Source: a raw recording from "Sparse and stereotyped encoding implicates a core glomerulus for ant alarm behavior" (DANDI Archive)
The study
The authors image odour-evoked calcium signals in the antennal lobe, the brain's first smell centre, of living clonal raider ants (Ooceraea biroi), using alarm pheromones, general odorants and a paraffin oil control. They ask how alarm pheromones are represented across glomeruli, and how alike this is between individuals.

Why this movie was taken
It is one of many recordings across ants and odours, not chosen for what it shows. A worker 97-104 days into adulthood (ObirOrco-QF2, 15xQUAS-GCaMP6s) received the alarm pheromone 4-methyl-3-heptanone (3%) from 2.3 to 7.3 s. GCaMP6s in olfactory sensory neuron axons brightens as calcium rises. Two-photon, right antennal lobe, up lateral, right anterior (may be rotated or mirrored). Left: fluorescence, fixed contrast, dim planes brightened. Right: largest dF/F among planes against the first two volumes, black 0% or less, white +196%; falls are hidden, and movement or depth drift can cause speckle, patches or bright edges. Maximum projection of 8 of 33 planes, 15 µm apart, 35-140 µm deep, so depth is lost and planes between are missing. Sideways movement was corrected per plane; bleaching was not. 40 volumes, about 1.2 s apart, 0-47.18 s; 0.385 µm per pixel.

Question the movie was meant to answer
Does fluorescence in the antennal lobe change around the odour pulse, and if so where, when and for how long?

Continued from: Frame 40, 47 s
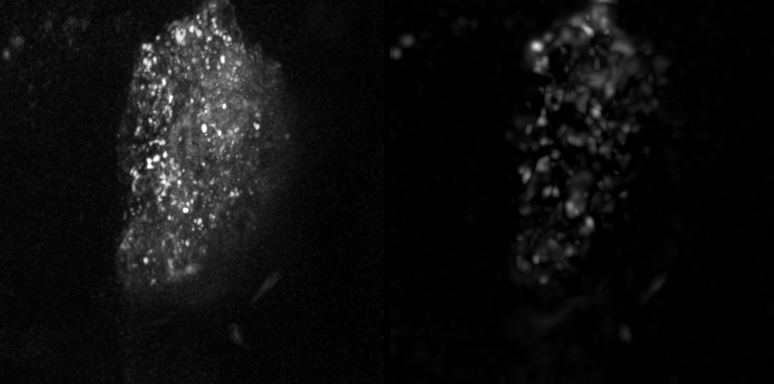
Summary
Olfactory sensory neurons send receptor-specific axons from the antenna into antennal lobe glomeruli. When odour makes them fire, calcium enters their terminals and GCaMP6s brightens. Before the pulse at 2.3 s, no glomerulus-sized region brightened clearly. During 4-methyl-3-heptanone, beads along a neurite outside the posterior side of the lobe rose first, at 4 s, and faded smoothly by about 13–15 s. A compact posterior-lateral region began to rise by 5 s, filled by 6 s and had its lateral part at the top of the change scale by 7 s. That part stayed at the top long after odour ended at 7.3 s, through 11, 19 and 34 s, but its saturated core shrank steadily, and by 47 s it had lost roughly two fifths of its rise, though it was still raised. Its medial neighbour traded brightness with it as tissue moved. A weaker anterior region rose from 7 s, peaked at about 12 s, halved by 15 s and was a trace by 29 s; a fainter patch lateral to it followed a similar course. Elsewhere, many small rises filled and cleared the lobe, with abrupt losses at 29, 34 and 41 s. Puncta rearranged in the same steps, so tissue movement in depth is likelier than widespread firing.

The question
Yes, in part. Fluorescence rises around the pulse, convincingly in one glomerulus-sized posterior-lateral region: absent at 4 s, present at 5 s, strong at 6–7 s, slowly declining later and still raised at 47 s, so its end was not recorded. The anterior region, visible by 7 s and thin at 19 s, is probably a second response, shaped partly by movement. The beads outside the lobe rise from 4 s for about ten seconds. The medial cap near the looped structure tracks anatomy and is probably movement. Odour cause is supported by timing and by comparison: another ant given this pheromone shows a similar pair, a long posterior-lateral and a shorter anterior rise, while this ant given 6-methyl-5-hepten-2-one shows neither clearly. Another trial of this pheromone in this ant also brightens posterior-laterally, but movement obscures it. Sparse responses fit earlier work on this species (PMC11265976). It is not proven here, since the paraffin oil control is missing. Saturation, depth shifts, unsampled planes and hidden falls leave response size, inhibition and the number of recruited glomeruli unresolved.

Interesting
1. The posterior-lateral signal outlasts the odour by tens of seconds, longer than GCaMP6s decay alone usually explains, and fades slowly. Sensory neurons may keep firing, pheromone may linger, or a depth offset may add signal. The shorter anterior rise argues against lingering odour alone, unless its receptors are less sensitive. I am sure of the persistence and fairly sure of the decline, but unsure of the cause. Repeated pulses with measured odour clearance, antennal recordings and a calcium-insensitive red reference would separate these.

2. The responding region seems to have two parts that brighten in alternation, volume by volume, as tissue moves. They could be neighbouring glomeruli with different receptors, or one glomerulus cut unevenly. My confidence is low. Finer depth sampling, a dose series and glomerular boundary staining would test this.

3. The beads outside the lobe brighten before the glomeruli, and do so just after onset in two other recordings of this ant, once with a different alarm pheromone. They could be a labelled neuron answering many odours or the airflow change; movement locked to the pulse is less likely given their smooth decay. Their timing is certain, their identity is not. A paraffin oil control, an odour-free air switch and tracing of the neurite would help.

